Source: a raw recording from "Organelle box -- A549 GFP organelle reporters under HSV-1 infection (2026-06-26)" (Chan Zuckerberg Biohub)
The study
Live A549 human lung adenocarcinoma cells, each well carrying one GFP-tagged organelle marker, are left uninfected or infected with mCherry-tagged herpes simplex virus 1 and imaged on a spinning-disk confocal.

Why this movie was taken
It is one of 32 infected fields (MOI 3, wells B1 and C1) for the NPM1 marker, with 9 uninfected control fields in well A1. The collection pairs organelle reporters with label-free phase, virus and DNA signals. Nobody chose this field for what it shows. Top left: GFP-NPM1 (nucleolus marker), maximum projection that may not span the cells' whole depth. Top right: label-free phase reconstructed from brightfield, one plane. Bottom left: viral mCherry, which fills infected cells, one plane. Bottom right: Hoechst (DNA), one plane. There are 7 frames, 3 h apart, 0 to 18 h after virus was added; 0.352 µm per pixel. Contrast is fixed, gamma is 0.7 and the brightest parts can saturate. Bleaching, drift and focus are uncorrected. Cells can move, divide or detach unseen between frames; fields of one well may overlap.

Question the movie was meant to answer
Do the NPM1 signal, the DNA stain, cell shape and viral mCherry change over 18 h after virus is added, and if so, when and in which cells?

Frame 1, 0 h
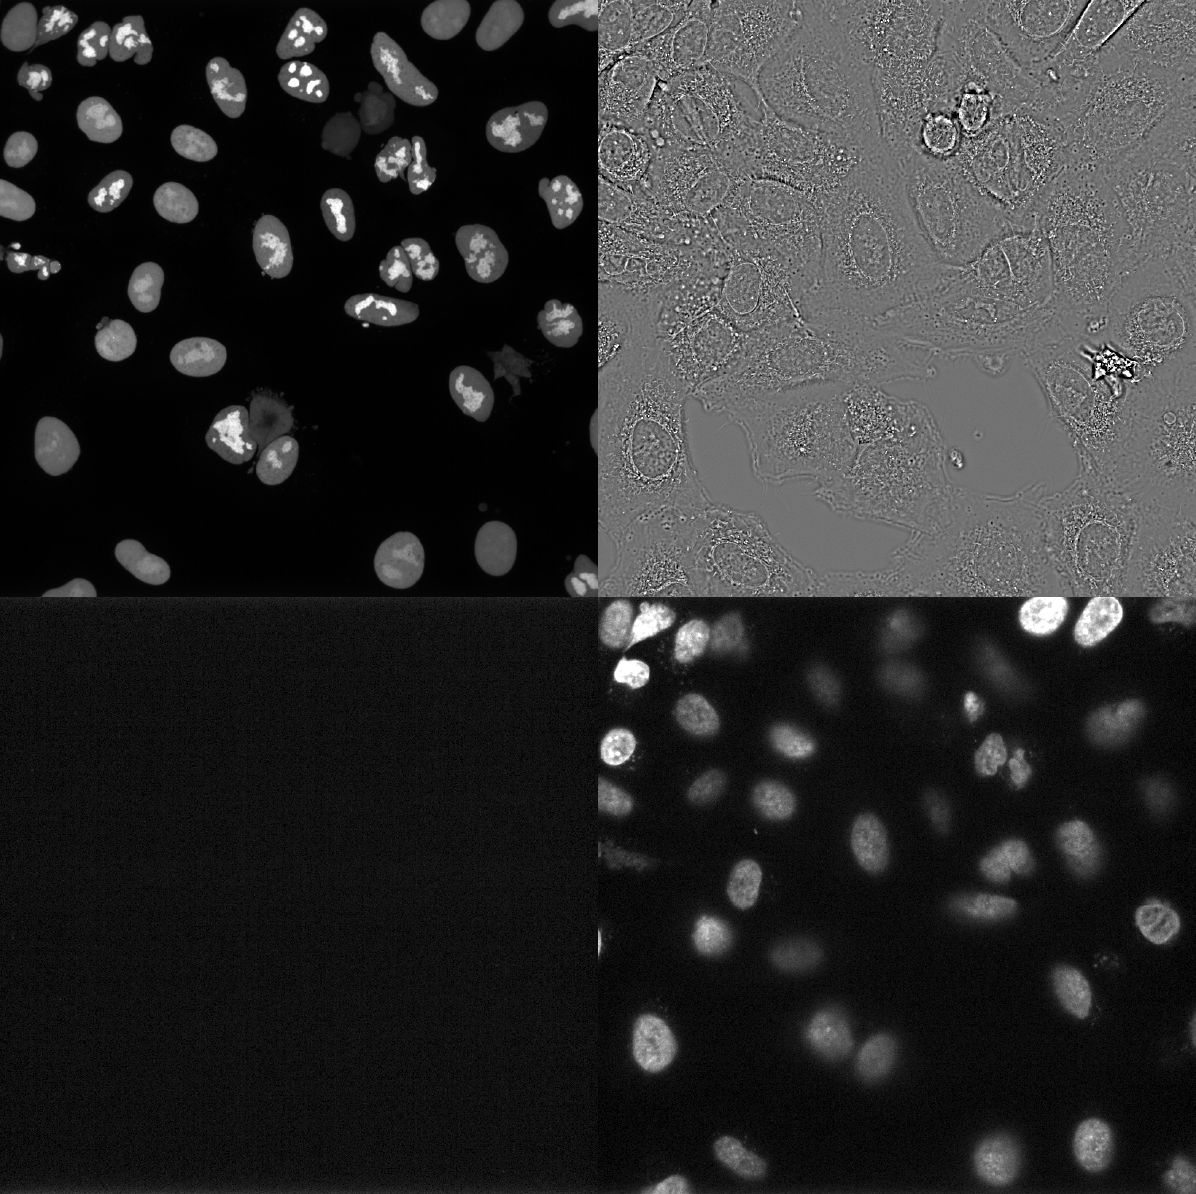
These A549 cells carry GFP-NPM1, a protein that normally concentrates in the outer granular region of nucleoli, where it helps assemble ribosomal subunits, while exchanging with a nucleoplasmic pool. HSV-1 replicates its DNA in the nucleus. In other work, its replication compartments enlarge there, push host chromatin toward the nuclear edge and disrupt nucleoli, with NPM1 spreading into the nucleoplasm. This experiment asks whether and when that happens in each cell, using viral mCherry to report viral gene expression.

At 0 h no cell shows mCherry above background, as expected before the virus has had time to express its genes; this says nothing about which cells have taken up particles. The monolayer is mostly spread and attached around a cell-free gap, though a few rounded cells and one shrivelled remnant show some loss of health before any viral effect. Nucleoli already differ between cells: many nuclei hold bright, irregular NPM1 bodies, while others have mostly diffuse NPM1 with faint nucleoli, perhaps from differing reporter levels, cell-cycle stage or stress. Some nuclei are lobed or have small satellite fragments, probably from division errors or damage. Hoechst shows mostly textured chromatin filling oval nuclei, but differences in its brightness partly reflect focus. Diffuse NPM1 alone therefore cannot identify infection; each cell needs its own baseline.

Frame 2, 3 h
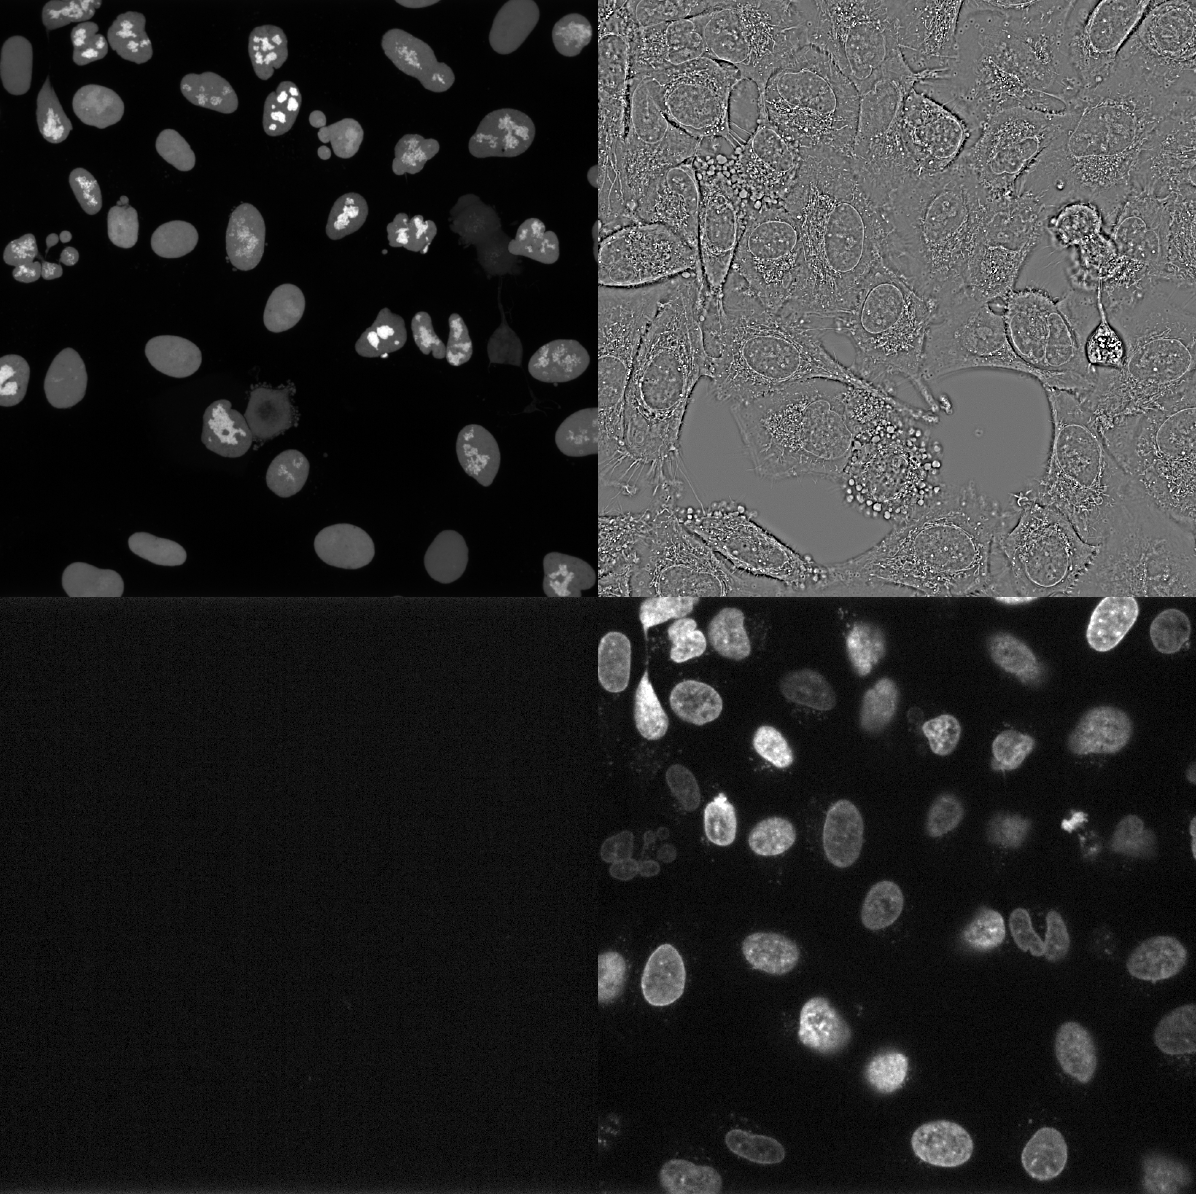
The cells are still before detectable viral mCherry expression at 3 h. Incoming genomes and immediate-early transcription could already be active, but this reporter cannot show either. Most bright NPM1 nucleoli persist, some looking more broken into patches, while several initially faint ones, as in nuclei below and left of the gap, are now almost smooth. NPM1 contrast within nuclei has dropped by about a quarter since 0 h, and uninfected fields show little or no such drop over the same 3 h. Early nucleolar stress from virus exposure is therefore likelier than ordinary remodelling, but without mCherry it cannot be tied to infection of a given cell.

One cell bordering the gap has changed sharply: it was spread at 0 h and is now covered in rounded blebs, with sparser nucleolar NPM1 and brighter Hoechst. Its cortex is probably detaching from the membrane under contraction, as in early apoptosis, though its nucleus remains whole. Cells at the upper left and lower left also bleb, and an uninfected cell can do so too, so blebbing does not mark infection. The rounded, condensed cells appear to be dying remnants that have shifted.

Chromatin shows sharper texture and rims in many nuclei, but improved focus probably explains much of that, so it is not yet evidence of viral chromatin margination.

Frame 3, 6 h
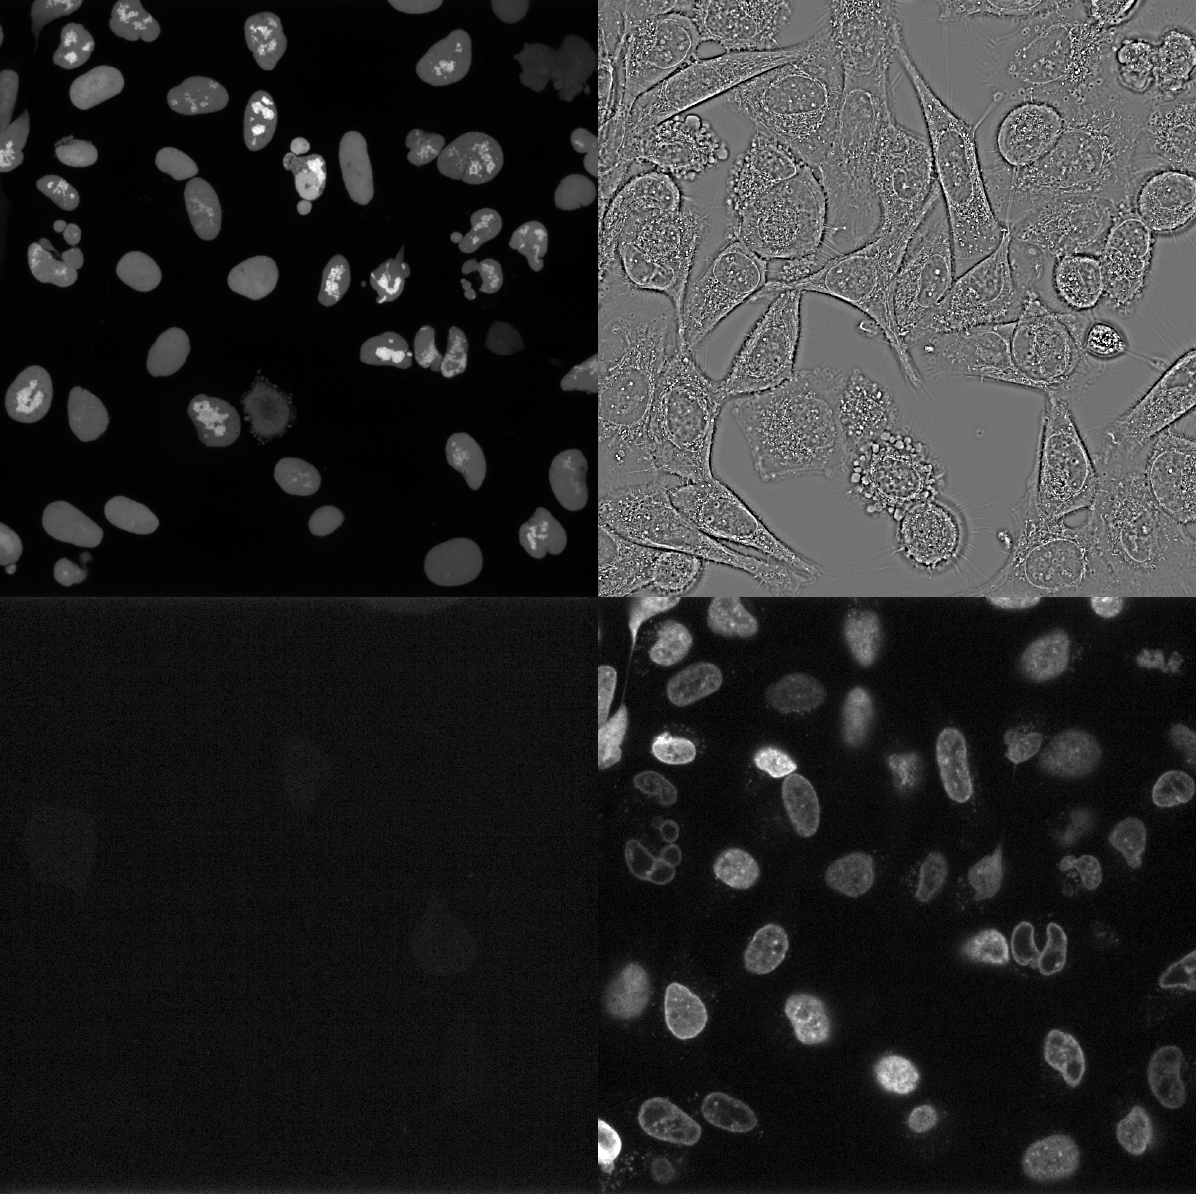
Viral gene expression has become detectable in a few cells: mCherry now rises faintly in the multi-lobed cell at the left, the cell with paired curved nuclei, a cell with satellite fragments, and one at the top edge. It is only just above background in the cell right of the gap and in a lower-left pair. Chromatin in the multi-lobed and paired nuclei has thinned inside and lines the nuclear rim, as expected if viral replication compartments are growing, although rims were already visible at 3 h and their unusual shapes complicate this. Their NPM1 is patchy rather than fully dispersed, and weaker in the left cell, so expression can begin before nucleoli are lost.

The right-of-gap cell and the lower-left pair also have hollowing chromatin, and the former has dimmer NPM1 nucleoli, so nuclear remodelling is already under way where the reporter is barely visible. Other hollow nuclei without mCherry may be infected below detection.

Many cells have retracted into spindles or rounded up, opening the monolayer. Uninfected fields do the opposite over the same hours, spreading into their gaps, so the retraction probably belongs to infection or virus exposure even though it extends well beyond mCherry-positive cells. The blebbed cell persists with its nucleus whole, so it has not fragmented in the 3 h since.

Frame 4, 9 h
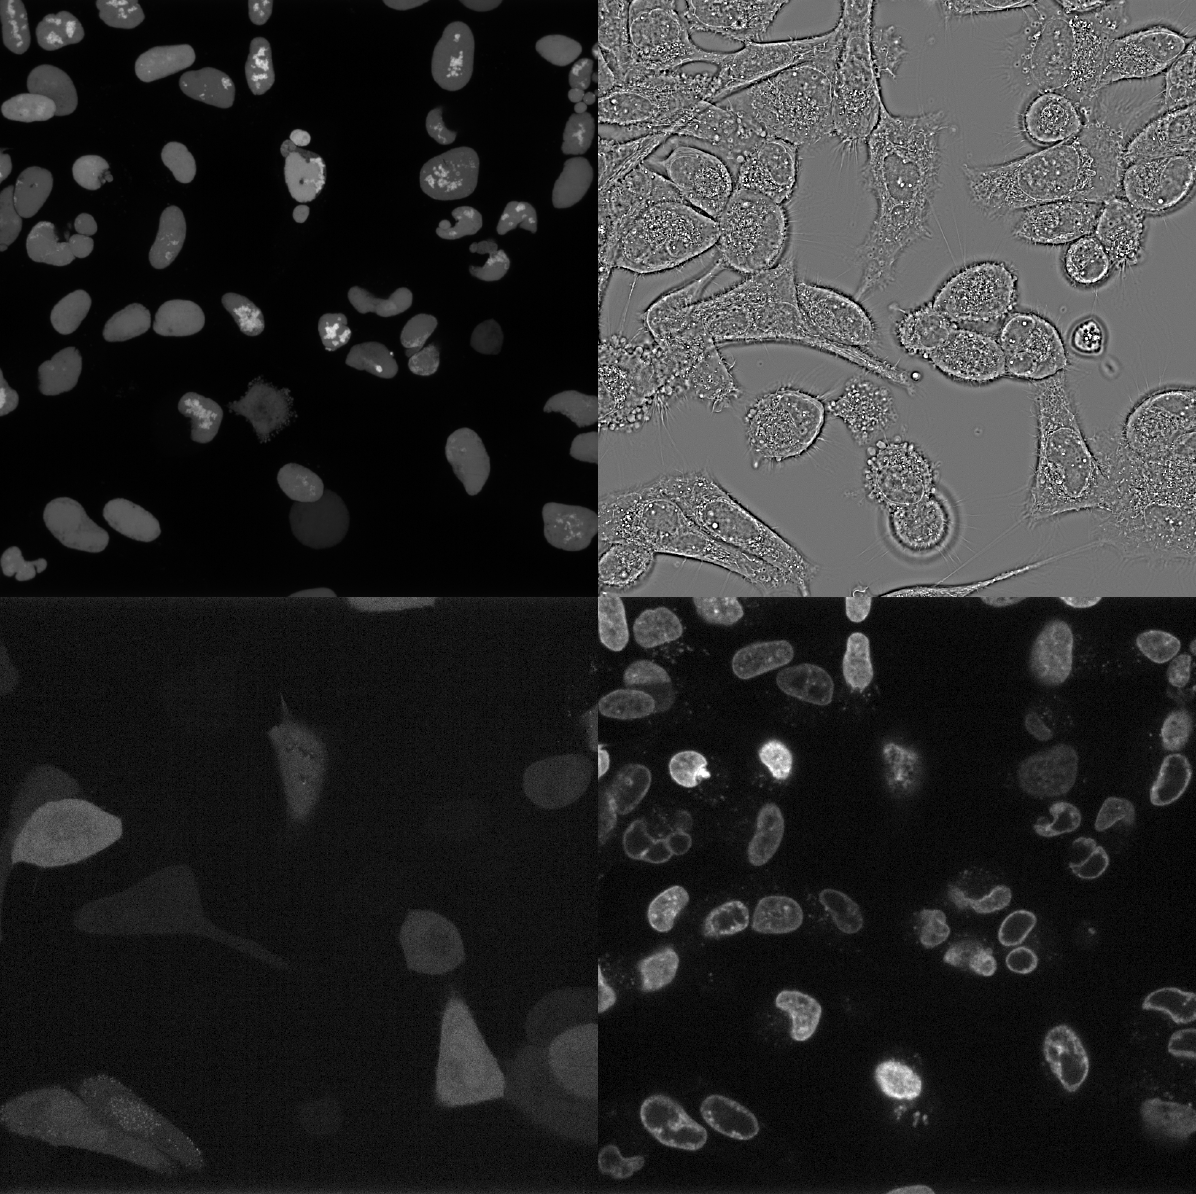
Viral gene expression has risen sharply since 6 h: the four clearest cells then are brighter, the barely positive right-of-gap cell and lower-left pair are now plain, and mCherry has appeared in others at the right edge. NPM1 is now leaving nucleoli in infected cells. The right-of-gap cell and the multi-lobed cell have lost most of their NPM1 patches, the paired nuclei keep only residues, and the satellite-fragment cell has NPM1 pushed to one side. Strong chromatin rims around hollow interiors in several of these nuclei fit expanding replication compartments that displace chromatin and disrupt nucleoli. Only about 2 of 13 clearly mCherry-positive nuclei keep NPM1 patches, against 17 of 27 others, though the lower-left pair already had smooth NPM1 at 3 h, before its mCherry appeared.

The rounded cell beside the blebbed one now has faint mCherry and dim NPM1 throughout, and only small DNA clumps lie in the imaged plane. Its nuclear envelope has probably broken down, by death or mitosis; dividing cells in uninfected fields also show dim NPM1 throughout the cell. Some infected cells stay spread, so expression does not require rounding.

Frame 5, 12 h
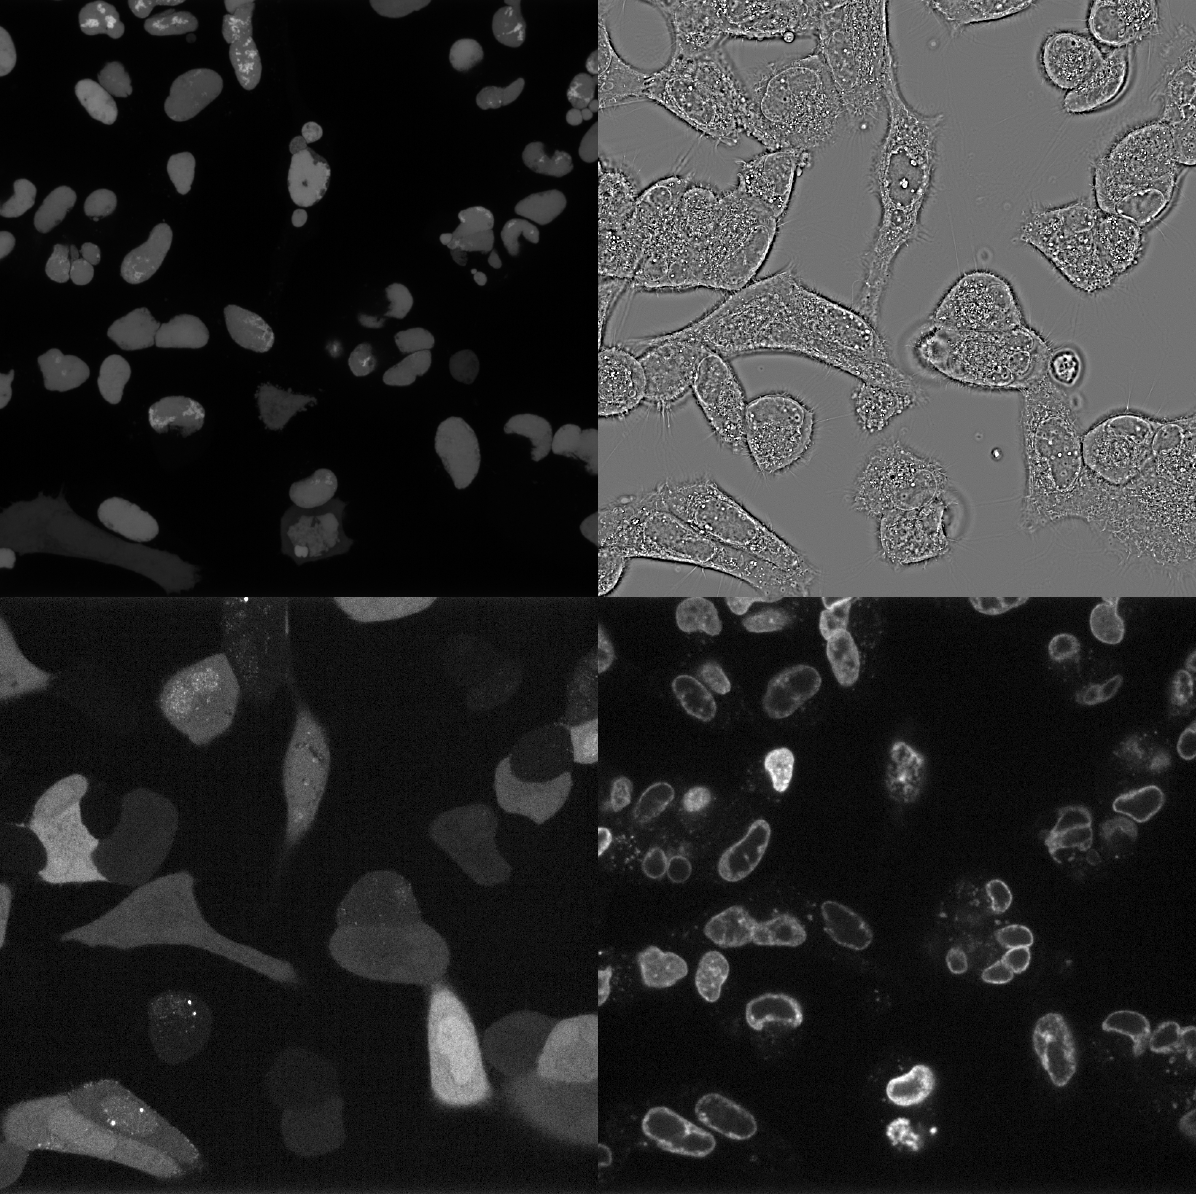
Most cells now express the viral reporter: mCherry is detectable over about 22 of 35 nuclei, up from 13 of 40 at 9 h, and the right-of-gap cell is the brightest. This may be slower expression in cells infected at the start as much as spread between cells. The bean-shaped nucleus left of the blebbed cell was chromatin-filled with bright NPM1 at 9 h. Now its chromatin lines a hollow interior, NPM1 is squeezed to one edge and mCherry is only faint apart from grains near the nucleus, so nuclear remodelling can be well advanced when the reporter is still weak.

In one lower-left infected cell, NPM1 has left the nucleus and fills the cytoplasm at similar strength while its chromatin rim persists, probably because the nuclear barrier has failed; its partner still retains NPM1.

In the central cluster, mCherry was confined to the paired-nucleus cell at 9 h and now runs evenly through the whole lower body, where borders have blurred, so those cells have probably fused, though overlap is possible. The upper cell stays separate, with the lower body about 1.7 times brighter.

The rounded cell beside the blebbed one has regathered NPM1 around clumped DNA, favouring abnormal mitotic exit over death. The blebbed cell has smoothed and flattened, weakening my apoptosis reading. Its chromatin now lines a darker interior and mCherry is just detectable, so infection is probably reaching its nucleus.

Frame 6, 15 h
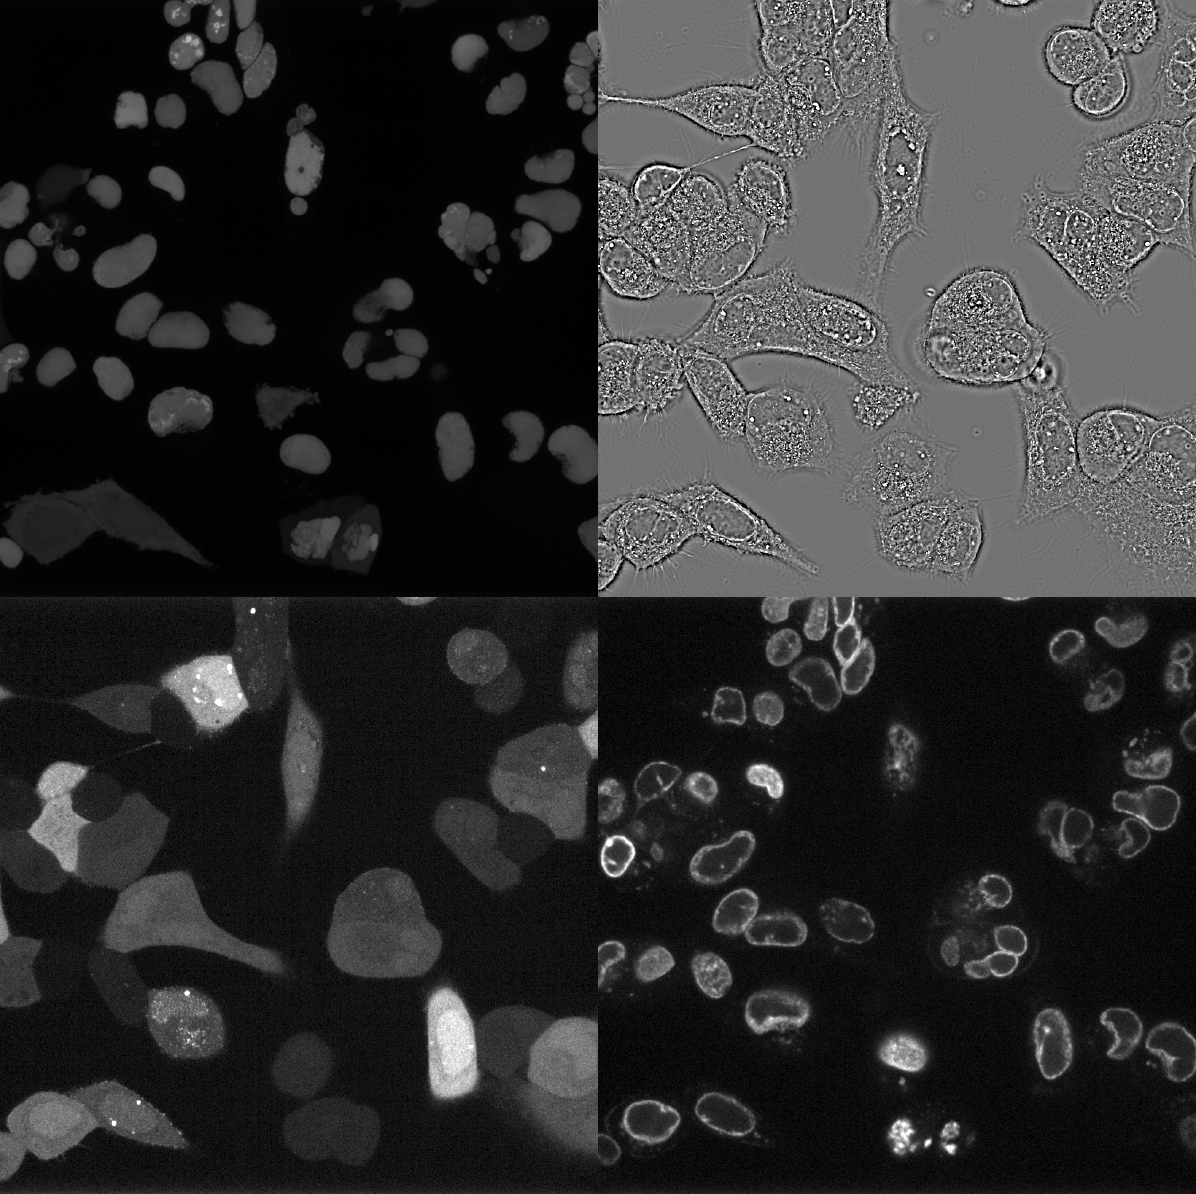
Nucleolar disruption has become the common state. NPM1 is now nearly smooth in most nuclei, including several that held patches at 12 h, such as the elongated nucleus in the left cluster, while mCherry appears in more cells and hollow, rimmed chromatin is widespread. About a fifth of nuclei still keep patches, so infection remains asynchronous; in uninfected fields nearly every nucleus keeps its nucleoli at this time.

The lower-left partner cell has also lost its nuclear NPM1, which now dimly fills both cells around persisting chromatin rims. A strongly mCherry-positive cell in the left cluster looks similar. Nuclear retention has probably failed, but the brightest cell, right of the gap, still keeps NPM1 nuclear, so viral expression alone does not set the timing. mCherry puncta over or beside nuclei in several cells might mark assembly sites or aggregates.

The rounded cell now appears as two adjoining cells with clumped nuclei and different levels of cytoplasmic NPM1, supporting abnormal division. The once-blebbed cell has spread, weakening apoptosis further; chromatin fills its nucleus in the imaged plane, so the hollowing seen at 12 h is not evident now. In the central cluster the lower body is still brighter than the upper, by about 1.4 times. The gap is narrowing, but equal rises in separate cells could do that, so fusion of the two bodies is unproven.

